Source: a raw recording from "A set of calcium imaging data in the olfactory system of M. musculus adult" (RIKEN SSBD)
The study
The authors use in vivo two-photon GCaMP imaging in adult mice to record sensory neurons, their axon terminals in the olfactory bulb, and mitral/tufted cells, comparing activity during nasal airflow and during odors.

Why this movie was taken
It is one of a series of repeated trials on the same field (anterior1) at different airflow rates (files at 50, 100, 200 and 300 are listed); this is rate 50 (probably mL/min), trial 4. It was not chosen for what it shows and may be uneventful. GCaMP (variant not recorded) reports calcium in olfactory sensory neuron axon terminals in glomeruli. Both panels show the same 509 x 509 µm field. Left: fluorescence, gray. Right: dF/F against the mean of 0-9 s; black no change, red +12%, yellow +32%, white +60% or more, blue -10%, cyan -20%. Frames are 0.429 s apart, 0 to 44.2 s, as a 3-frame running mean. Airflow times are not recorded; onset near 13 s is only inferred from other sampled trials, and the end is unknown. There is no motion or bleaching correction. Single sniffs cannot be resolved, and fast flicker or banding may be aliasing.

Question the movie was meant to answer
Does calcium in the axon terminals change with nasal airflow at this rate and, if so, when and in which glomeruli?

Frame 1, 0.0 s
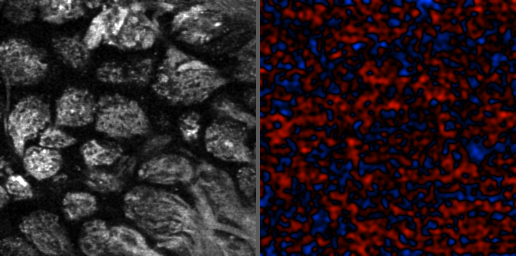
Olfactory sensory neurons in the nose send their axons to the olfactory bulb, where those expressing the same receptor converge on shared glomeruli and release glutamate onto mitral/tufted and periglomerular cells. Here GCaMP fills the axon terminals, so each glomerulus appears as a bright, mottled island. The dark gaps between them probably hold unlabelled juxtaglomerular cell bodies and vessels, and the parallel strands sweeping into the large glomeruli, clearest at one corner of the field, are axon bundles of the olfactory nerve layer.

In these terminals, spikes arriving from the nose open calcium channels, and the calcium both triggers release and brightens GCaMP. From other work, many sensory neurons respond to the mechanical force of airflow as well as to odorants, through the same cAMP cascade, while GABA and dopamine from local interneurons can restrain terminal calcium. The trial asks whether a low airflow drives these terminals, and which ones.

For now the terminals are at rest: small rises and falls are scattered across glomeruli and gaps alike, and none fills a glomerulus, as expected of noise. The resting brightness differs between glomeruli, but this may reflect GCaMP level, axon density or depth as much as resting calcium. This frame also belongs to the baseline, so little deviation is expected.

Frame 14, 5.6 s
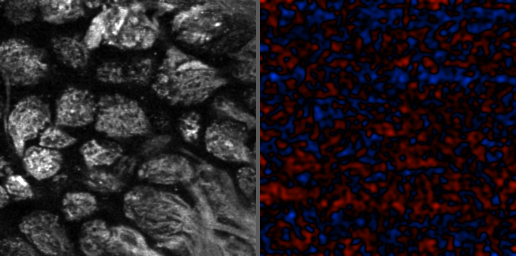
The sensory terminals stay near rest through the first 5.6 s: no glomerulus brightens or dims as a unit and holds the change. That matters because the axons in one glomerulus share a receptor, so a real input should lift most of that glomerulus together and stop near its border. Instead, the weak rises and falls, mostly within about 10%, form horizontal bands that cross several glomeruli and the dark gaps between them, strongest low in the field near 3.9 s, and they shift or fade within a second or two. Such bands fit brief tissue movement from breathing or heartbeat, or scan noise, better than receptor-specific firing.

The terminals are not necessarily silent. If the mouse is breathing through its nose, each breath could drive small calcium pulses, which this sampling and averaging would blur. The glomeruli also keep their positions and inner texture, so the same terminals remain in focus, giving a steady baseline for judging any later airflow response.

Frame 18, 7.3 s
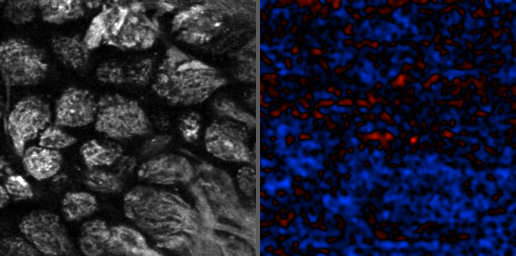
The terminals still show no glomerulus-specific activity, but fluorescence sags weakly across much of the field. The dip starts near 6.4 s as a band below the middle of the field; by 7.3 s it averages about 3% over glomeruli in the lower half and about 1% above. It runs across many glomeruli and the incoming axon bundles without following single glomerular borders.

Lower calcium in one receptor's axons should dim its own glomerulus, so this pattern points to a shared cause, most likely a slight depth shift of the tissue with breathing or a change in blood flow. A common fall in breath-driven calcium across many terminals is also possible: the gaps dim by less than 1%, but their signal is mostly background, so they cannot separate the two. The few small brighter spots, such as those near the lower edge of the large central glomerulus, fill no glomerulus and are probably noise or slight movement. Because this still belongs to the baseline, later changes of this size should not count as airflow responses.

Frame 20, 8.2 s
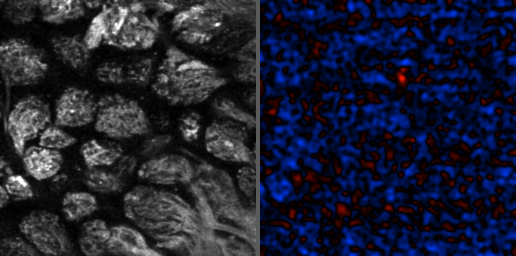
The sensory terminals remain at baseline, and the sag moves rather than lifts. By 8.2 s it has eased in the lower half of the field, from about 3% to 2%, and deepened above, from about 1% to 2%, leaving weak, patchy dimming across glomeruli. A loss this small and shared, sliding over the field within a second, favours slight tissue movement over a drop in one receptor's input, though a short blood-flow change or a common dip in breath-driven calcium remains possible.

One small focus is brighter, at the edge of a dim, mottled glomerulus facing the large triangular one. It peaks near 17% at 7.7 s and is already weaker at 8.2 s. It covers only a fraction of a glomerulus, whereas input through a shared receptor should recruit much of it. A few active terminals could produce it, but so could a slight shift of the glomerular edge, and low resting fluorescence there would exaggerate the fractional change. Because neighbouring averaged frames share data, its persistence is weak evidence for calcium entry.

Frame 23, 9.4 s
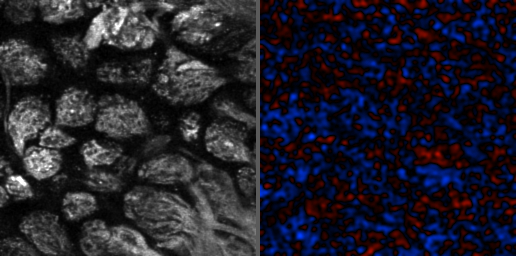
The sensory terminals remain at baseline, with no glomerulus taking on a coherent calcium rise. The weak dimming that dominated the field at 8.2 s gives way by 9.0 to 9.4 s to a mix of small rises and falls. This return toward the mean argues against a lasting loss of receptor-driven input or steady bleaching at this stage.

The most telling change is at the oval glomerulus above the large striated one. Its upper border brightens from 9.0 s, and by 9.4 s a dimmer strip lies just below, within the glomerulus. Terminals sharing a receptor should rise together, so this opposed pair better fits a slight tissue displacement, probably from breathing or pulse, than calcium entry.

The small focus beside the large triangular glomerulus weakens by 8.6 s and is lost by 9.0 s. A brief event in a few terminals could do this, but so could movement, and no glomerular response followed.

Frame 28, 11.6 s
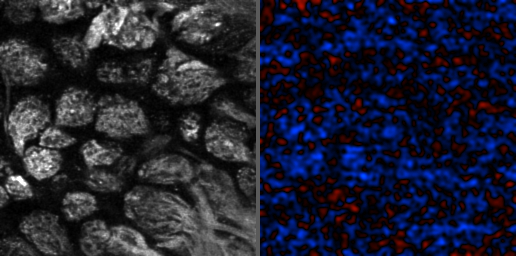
The sensory terminals stay near rest, with no glomerulus showing a coherent calcium rise, but from about 10.7 s weak dimming builds and by 11.6 s covers much of the field. It averages only about 2% over the glomeruli and still spreads across many of them and the axon bundles, so a shared cause such as a slight depth shift or blood-flow change remains most likely. Slow bleaching is harder to exclude now that these frames lie outside the 0-9 s reference.

The dimming is not quite uniform. It is about twice the average over the small angular glomerulus left of the oval one from 11.2 s, and over the bright round glomerulus beside it by 11.6 s. Lower ongoing input or presynaptic inhibition could lower terminal calcium there, but the first patch spills into the tissue below, which weakens that reading.

The opposed bright and dim strips at the oval glomerulus fade by 10.3 s, supporting a brief displacement. All this precedes the inferred airflow onset, so it cannot yet be linked to airflow.

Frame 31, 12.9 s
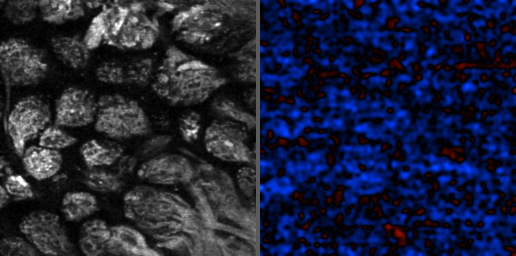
The sensory terminals still show no coherent calcium rise in any glomerulus. The shared dimming deepens slightly and spreads: by 12.4 to 12.9 s it averages about 3% over glomeruli in both halves of the field, with no single glomerulus standing well apart. The patches over the angular and bright round glomeruli have merged into broader bands, which weakens the idea of presynaptic inhibition or reduced input confined to them. Slight defocus, a blood-flow change or slow bleaching fits better.

At the oval glomerulus, a dim band now crosses the glomerulus and the adjoining axons, but it deepens as a whole instead of repeating the opposed pair near 9.4 s, so a sideways displacement is not needed to explain it. A small brighter focus persists from 11.6 s where the large striated glomerulus meets the one below. A few active terminals could cause it, but it stays at the border and recruits neither glomerulus.

If airflow starts near 13 s, it has had almost no time to act, so the trial enters that period from a slightly lowered baseline.

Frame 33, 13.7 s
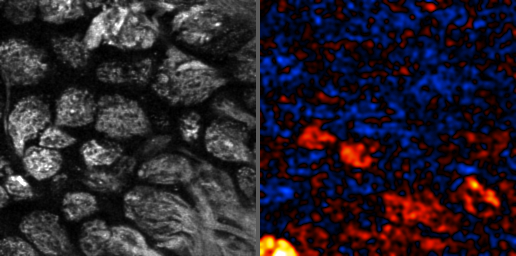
Sensory axons converging on particular glomeruli are now probably carrying more spikes, opening calcium channels in their terminals. This is the first coherent, glomerulus-sized activity of the trial. The small corner glomerulus low in the field responds first and most strongly, rising by about 10% at 13.3 s and, by 13.7 s, by nearly 30% on average and up to about 60% in its core. By then the angular glomerulus left of the oval one, a wedge-shaped neighbour, much of the large striated glomerulus and a fibrous patch beside the oval one rise by roughly 6-10% on average.

The rises respect glomerular borders, while the oval, bright round and most upper glomeruli stay flat or slightly dim. Movement would not sort them this way, so receptor-specific input fits better. The same glomeruli start at the same moment in repeat trials at this rate and at higher rates, so the burst is tied to the stimulus rather than to a chance sniff. Mechanical drive is plausible; in other work airflow excites sensory axons in about half of glomeruli (PMC13116878). Traces of odor in the air could contribute. The corner's lead may partly reflect its larger signal, frame averaging and scan order.

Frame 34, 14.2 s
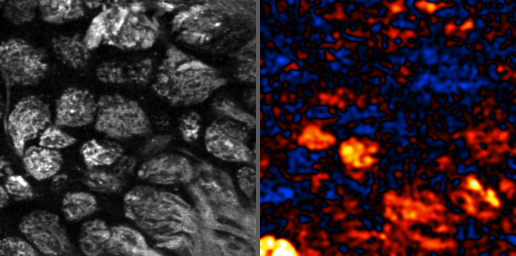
The sensory terminals in the glomeruli already recruited keep gaining calcium, and new ones join. The angular glomerulus left of the oval one climbs most clearly, from about 10% to 21-23%, and its wedge-shaped neighbour doubles to about 18%. The large striated glomerulus reaches only about 10%, while the corner glomerulus averages about 40%, with a quarter of it near 60%. Because each frame averages three, part of this ramp could be a sharper onset smoothed out, with slow GCaMP kinetics adding to it.

The fibrous patch also grows but stays uneven, averaging about 12% with foci above 30%. Calcium may be rising in a subset of incoming axons or in part of a glomerulus beneath them. Above it, the glomerulus near the field's edge rises by about 6%. Terminals cut by the upper edge of the field jump to about 12-19%, and a strip within the large upper glomerulus to about 14%, so recruitment now reaches the far side of the field. A small bright patch beneath the striated glomerulus also rises, by about 16%.

The oval and bright round glomeruli remain flat or slightly dim, and so does the large triangular one. This continued contrast strengthens the case for receptor-specific drive over movement, but cannot separate mechanical from odor input.

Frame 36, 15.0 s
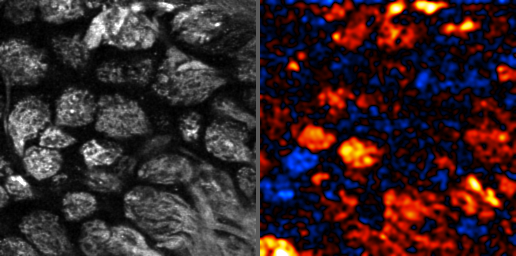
The response is now diverging between glomeruli: some sensory terminals are still gaining calcium while the earliest are past their peak. The strongest late recruits are terminals cut by the upper edge of the field, which reach about 30 and 47%, and a strip in the large upper glomerulus, near 30%. The two lobes of the bright glomerulus below that edge rise only weakly, to about 5 and 9%. These bright areas recur in the same places in repeat trials, so input fits them better than movement does. The edge glomerulus above the fibrous patch peaks at about 8%. Differences in receptor sensitivity or position in the nasal airstream could delay these axons.

The corner glomerulus falls from about 40% to 28% by 15.0 s, and the angular and wedge-shaped ones ease from about 27 and 22% to 22 and 17%. Sensory adaptation, presynaptic inhibition or a changing stimulus could explain this, so the input is not simply sustained.

The bright round glomerulus now dims by about 7-8%, starting near 14.6 s and within its own border, beside rising neighbours, as does a small glomerulus at the nearby field edge. Such confinement suggests reduced ongoing input or presynaptic inhibition.

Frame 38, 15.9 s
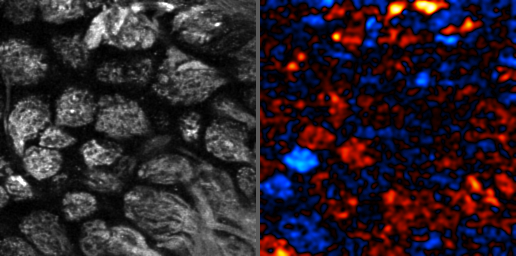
The axon terminals recruited near 13.3 s are now losing calcium, while another set falls further below baseline. The angular glomerulus drops from about 22% to 7% in 0.9 s, and the wedge-shaped, corner, striated and fibrous ones decline with it. Spike input has probably weakened enough for pumps to clear calcium faster than it enters, through adaptation, presynaptic inhibition or a fading stimulus. Terminals at the upper edge behave differently: the strongest peaks at about 52% at 15.4 s and still holds nearly 50%, so the decline does not reach all inputs at once.

The bright round glomerulus deepens to about 11-14% below baseline across nearly its whole area. Its edge neighbour stays dim, and the elongated glomerulus just above the corner one joins them after a slight rise. Such border-respecting dimming makes suppressed ongoing input more likely than local movement: fewer spikes from the nose, or GABA and dopamine limiting calcium entry. In the small patch beneath the striated glomerulus the sign reverses, from about 16% above baseline to 7-9% below, so calcium there undershoots right after excitation.

Between the bright upper strips, narrow dim ones appear. Unlike the bright ones, they vary between trials, so slight depth changes may contribute to them.

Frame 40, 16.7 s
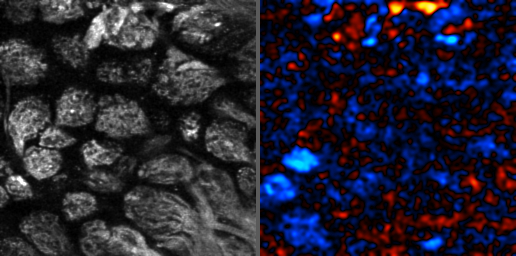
Calcium in the early-recruited axon terminals has almost returned to rest, while the suppressed group stays low or falls further, so the responses follow different time courses. The angular, wedge-shaped, corner and striated glomeruli are all within about 2% of baseline by 16.7 s. Their excitation thus lasted about 3 s, ended by adaptation, presynaptic inhibition or a fading stimulus. Terminals at the upper edge still hold about 20 and 37%, declining slowly, so some receptor inputs outlast others. A bright strip in the large upper glomerulus falls to about 8%.

The bright round glomerulus reaches its lowest level, about 13-16% below baseline and near 20% in places. Its edge neighbour deepens to about 10%, and the elongated one becomes more evenly dim at roughly 6-7%. The patch beneath the striated glomerulus falls to about 12-14% below. The rest of the field is close to baseline, so a shared drop cannot account for these. Reduced ongoing firing or lasting presynaptic inhibition could hold calcium down, perhaps while airflow continues. From other work, presynaptic inhibition of these axons acts largely within a glomerulus (PMC7335155); the bright round one shows no excitation first, which favours reduced firing in the nose there.

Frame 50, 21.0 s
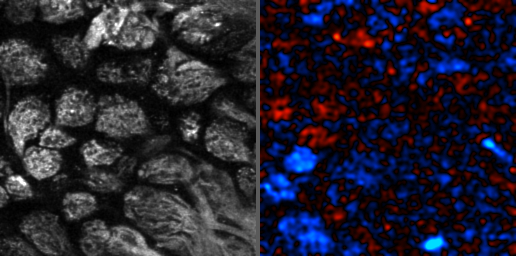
The last excitation decays, while terminals in the suppressed glomeruli still hold calcium below baseline more than 5 s after the dimming began. The upper-edge terminals fall from about 20 and 37% to about 1 and 8% by 21.0 s, so their response lasted about twice as long as that of the early glomeruli.

Either reduced sensory firing or slow presynaptic inhibition by GABA or dopamine could sustain the suppression. The bright round glomerulus recovers only gradually, to about 10% below baseline, while the elongated one stays near 7%. The edge neighbour becomes ring-like from 18.9 s, its core closer to baseline, so its terminals may not be equally affected. The small bright patch beneath the large striated glomerulus deepens to nearly 20%, and a narrow focus in the edge glomerulus above the fibrous patch falls to about 17%. Both rose at onset, so these are terminals whose calcium undershoots after excitation, perhaps through adaptation in the nose or inhibition fed back within the glomerulus. Recovery in one place and deepening in others argues against uniform bleaching or a shared depth shift.

The wedge-shaped glomerulus, excited at onset, drifts back to about 5% above baseline. The other early glomeruli do not rise again, so any continuing airflow is not visibly driving them.

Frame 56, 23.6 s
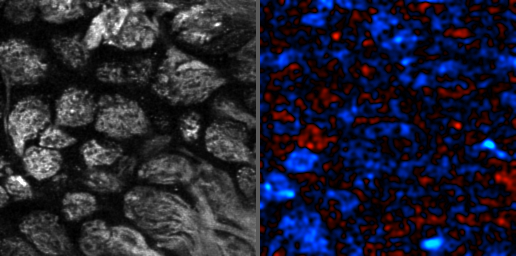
Calcium control in the terminals still differs between neighbouring glomeruli about 10 s after the inferred airflow onset. The wedge-shaped glomerulus, which borders the bright round one and was excited at onset, holds a weak rise of about 5%, some 6% above its surroundings. It may be a low, lasting remnant of input after the burst; a similar small excess appears in repeat trials at this rate, which makes a chance shift of the border less likely.

The bright round glomerulus stays about 10% below baseline, the elongated one about 7%, and the patch beneath the striated glomerulus near 20%. Such stability fits slow inhibition or reduced ongoing firing. The field has not shifted sideways by a measurable amount, though slow change in depth is not excluded. The edge neighbour dims most along one rim, about 16% against 7% in its core, and the narrow focus in the edge glomerulus above the fibrous patch stays near 18%. Both patterns recur in repeat trials, so they more likely mark subsets of terminals than local displacement.

The right upper lobe dims by about 5%, patchily. The angular, corner and striated glomeruli do not visibly reactivate.

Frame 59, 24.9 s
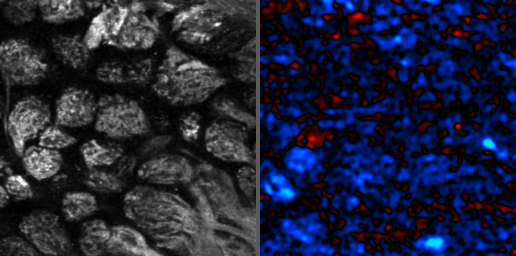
The sensory terminals show no new glomerulus-specific excitation; the main change is a weak, shared dimming that spreads across the middle and lower field. From 24.0 s it covers the oval glomerulus, and by 24.9 s it also crosses the angular glomerulus and their neighbours, averaging about 3%. The weak rises near the right edge fade as it spreads. A slight depth shift or blood-flow change fits this better than suppression of particular receptor inputs.

The longer-lasting differences persist on top of it. The bright round glomerulus stays about 8-9% low, while its wedge-shaped neighbour keeps a weak rise of 3-4%, now confined to a smaller core. The elongated glomerulus becomes patchier, perhaps recovering, and the edge neighbour remains dimmest along its rim.

The patch beneath the striated glomerulus and the narrow focus in the edge glomerulus both stay near 20% below baseline. Both lie in tissue at least as bright at rest as the average glomerulus, so low resting fluorescence does not exaggerate their loss. Their terminals rose at onset and have now been depressed for about 8 s, which points to a slow after-effect of excitation rather than a faulty baseline.

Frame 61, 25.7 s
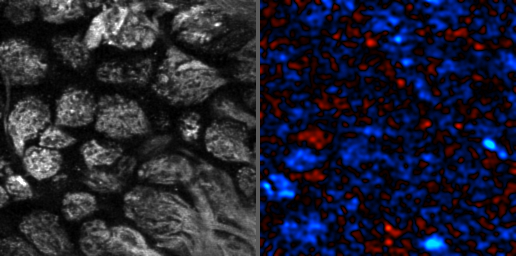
The sensory terminals gain no new excitation, and the shared dimming partly lifts within about 0.9 s, from about 3% to 2%. It clears first from the oval glomerulus and then from much of the surrounding tissue. Such a quick, common recovery favours a brief depth shift or blood-flow change over bleaching as its main cause.

The angular glomerulus, one of those excited at onset, stays about 5% low and by 25.7 s stands out more against its surroundings. Its axons could be less active or under presynaptic inhibition after their burst, but the dimming spills past its border and a similar patch came before airflow, so this is weak evidence.

The bright round glomerulus starts to recover, from about 9% to 6% below baseline, and its edge neighbour from about 11% to 8%. Most of this matches the lift of the whole field. A faint rise runs below the bright round glomerulus, but no shift of the glomerulus itself is detectable, so displacement need not explain its loss. The wedge-shaped neighbour fills out again at about 5%, while the patch beneath the striated glomerulus and the narrow focus in the edge glomerulus stay depressed.

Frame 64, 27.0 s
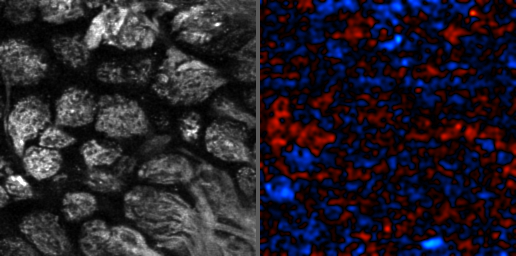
The suppressed terminals now regain calcium. Between 25.7 and 27.0 s the bright round glomerulus moves from about 6% to 3-4% below baseline, the elongated one from 5% to 2%, and its edge neighbour from 8% to 6%. The narrow focus in the edge glomerulus recovers from about 17% to 6%, and the patch beneath the striated glomerulus begins to follow. Part of this is the shared lift of the field, about 2%, but the focus gains much more. In trials at higher rates the sustained excitation collapses near 23-25 s, so airflow probably ends about then. Release from reduced firing or presynaptic inhibition after airflow would fit, though neither stimulus timing nor inhibition is recorded here.

A weak rise also spans two neighbours: the wedge-shaped glomerulus stays near 5%, and the taller one beside it gains about 3-4%, mainly along its outer side and lower part. A weak brightening at a similar level crosses glomeruli and gaps toward the other side of the field, so a shared change probably contributes. The angular glomerulus returns close to baseline, weakening the idea of suppression after its burst.

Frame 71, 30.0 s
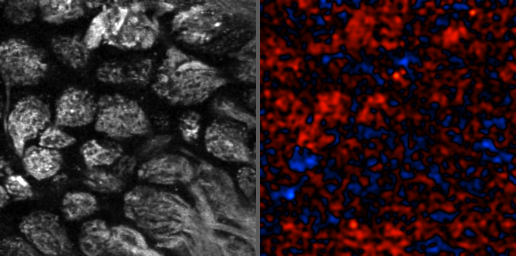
The sensory terminals enter a weak, widespread brightening rather than a second burst like the one at onset. From 29.2 s the glomeruli rise together to about 2% by 30.0 s, so a depth shift or blood-flow change probably contributes. Because fluorescence now sits above baseline, bleaching cannot explain much of the earlier sag.

The rise is strongest in a few glomeruli. The round one just above the wedge-shaped glomerulus starts to fill by 28.3 s and reaches about 6%, as does the left upper lobe by 30.0 s; the right lobe reaches 3%. Late input, or release from presynaptic inhibition, could add to the shared change there. The tall neighbour dips slightly near 28.3 s and returns to about 4%, close to the field as a whole. The wedge-shaped glomerulus stays at about 6-8%, and neither it nor the angular one shows a renewed burst.

Suppression continues to fade. The bright round glomerulus keeps a core about 3-4% low, its edge neighbour and the elongated glomerulus are back at baseline, and the patch beneath the striated glomerulus recovers from about 13% to 2% below. That last recovery is far larger than the field's own change, so its terminals have probably regained calcium.

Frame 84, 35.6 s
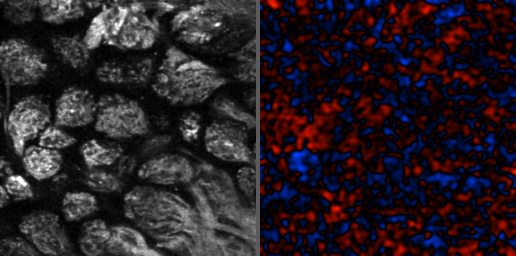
The sensory terminals settle back toward rest after the shared brightening, with no second glomerulus-specific burst. The brightening thins from about 2% to 1% by 30.9 to 31.8 s, then bands of weak rise and dimming come and go, fitting small depth or blood-flow changes.

The round glomerulus above the wedge-shaped one falls from about 6% to 3% by 31.8 s, regains a little within a band crossing its neighbours near 33.9 s, and loses it again. The two upper lobes follow a similar course, so shared change fits both better than late input. The wedge-shaped glomerulus, one of those excited at onset, keeps returning to about 4-5%, leaving a weak lasting rise possible.

The bright round glomerulus still has a dim core, roughly 4-5% low, some 20 s after its suppression began. Lasting presynaptic inhibition or reduced ongoing firing could hold its calcium down. An equally bright lobe near the upper edge is not dimmed, so bleaching of a bright glomerulus is an unlikely cause, though slow local change in depth is not excluded. The narrow focus in the edge glomerulus recovers to near baseline by 33.5 s, and the edge neighbour has recovered by 35.6 s.

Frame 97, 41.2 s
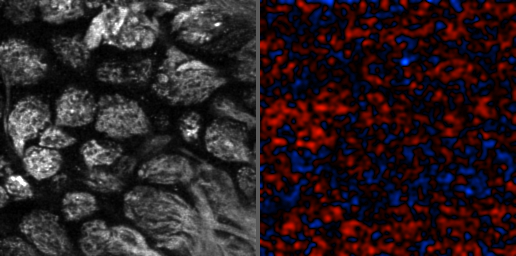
The sensory terminals show no second burst: the glomeruli excited near 13 s stay close to rest, so that activation remains a single transient in this trial. Instead, weak shared brightening builds by 38.6 to 39.5 s, to about 3% over the glomeruli. It then thins by 41.2 s, while a dim band crosses several glomeruli and the axon bundles, fitting small depth or blood-flow changes.

The bright round glomerulus stays about 4% low across much of its area until about 37 s. Its dim area breaks up as the field brightens and only partly returns at 41.2 s, yet it remains 4-5% below the other glomeruli throughout. The deficit was therefore probably masked rather than abolished; lingering presynaptic inhibition or reduced firing remains possible, as does local drift.

Its wedge-shaped neighbour reaches about 6% near 36 s, drops to about 1% at 38.6 s, then fluctuates. Against the other glomeruli it no longer stands out by 38.6 s, so any lasting rise after its burst at onset has ended or fallen into the noise.

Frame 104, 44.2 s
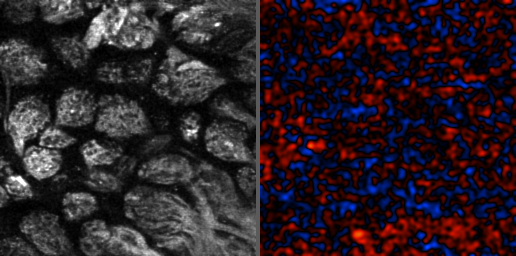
The sensory terminals end the trial near rest, with no second burst and no rebound. Weak shared brightening of about 2% returns by 42.1 s, especially over the lower glomeruli and incoming axon bundles, then gives way to mixed rises and falls, leaving a band along the lower edge. It still crosses glomerular borders, so depth or blood-flow change remains most likely.

The bright round glomerulus keeps a faint dim patch through 43.3 s that breaks up by 44.2 s, so its suppression is no longer clearly distinguishable from noise. Its wedge-shaped neighbour keeps only a focus at their shared border, so no lasting rise remains there.

This trial's clearest answer is therefore a receptor-selective excitation starting near 13 s, about 3 s long in the early glomeruli and about twice that in terminals at the upper edge, with slower dimming in a few other glomeruli and an undershoot in small patches that were first excited. The same pattern starts at the same time in repeat trials and lasts longer at higher rates, so it is tied to the airflow stimulus. Whether force on the sensory neurons or odor carried in the air drives them remains unproven.

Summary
Olfactory sensory neurons sharing a receptor send their axons to common glomeruli. Spikes there open calcium channels, driving glutamate release and brightening GCaMP; from other work, GABA and dopamine can restrain this calcium. Until about 13 s the terminals stayed near rest, with weak shared changes of about 3% or less, probably from depth shifts or blood flow. From 13.3 s calcium rose in selected glomeruli: a corner one first, to about 40% on average and 60% in its core, then the angular (27%), wedge-shaped (22%) and large striated (10%) ones, peaking near 14.2-14.6 s and clearing by 16.7 s. Terminals at the upper edge rose later, to about 30 and 50% at 15.0-15.4 s, and faded only by about 21 s. The bright round glomerulus fell from 14.6 s to about 13-16% below baseline by 16.7 s; its edge neighbour and an elongated glomerulus dimmed less. A patch beneath the striated glomerulus and a focus in the edge glomerulus on the right rose first, then fell nearly 20% below baseline. Most suppression lifted between about 25.7 and 30 s. Later changes were weak and shared, and no second burst followed through 44.2 s.

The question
Yes for calcium and timing; the cause is less certain. At 13.3-14.6 s the corner, angular, wedge-shaped and large striated glomeruli rise within their borders, with a patchier rise in the fibrous patch, and at 14.2-15.4 s upper-edge terminals follow, while the oval, triangular and others stay flat. From 14.6 to about 26 s the bright round, elongated and edge glomeruli dim. Three repeats at this rate and trials at 200 and 300 show the same glomeruli rising at the same moment and the bright round one dimming, so the pattern is locked to the stimulus. The striated and angular responses are larger at 300. No measurable sideways movement accompanies it; depth shifts are not excluded, and the smallest late changes are insecure. Airflow times are not recorded, and nothing here separates mechanical drive from odor carried in the air. In other work airflow excites sensory axons in about half of glomeruli (PMC13116878).

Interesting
1. The bright round glomerulus dims without being excited first, and dims more and longer at higher rates. Presynaptic inhibition by these circuits is thought to act largely within a glomerulus (PMC7335155), so reduced ongoing firing in the nose may fit better, for example if airflow washes away an ambient odor; this is a guess. Blocking GABA-B and D2 receptors, switching to filtered air and recording spikes in the nose would separate these.

2. Early excitation lasts only about 3 s here, but at rates 200 and 300 the corner glomerulus stays high until about 23 s. If the airflow schedule was the same, the burst at rate 50 ended while air still flowed, as adaptation in the nose would predict when drive is weak; prolonged odor also reduces input peripherally (PMC4585128). Logging airflow would test this.

3. Two small patches rise and then undershoot for about 10 s. At rate 300 both stay raised until about 23 s and dip only afterwards, so the undershoot seems to follow loss of drive. Adaptation or feedback inhibition within the glomerulus could cause it; confidence is moderate, because depth change is not measured.

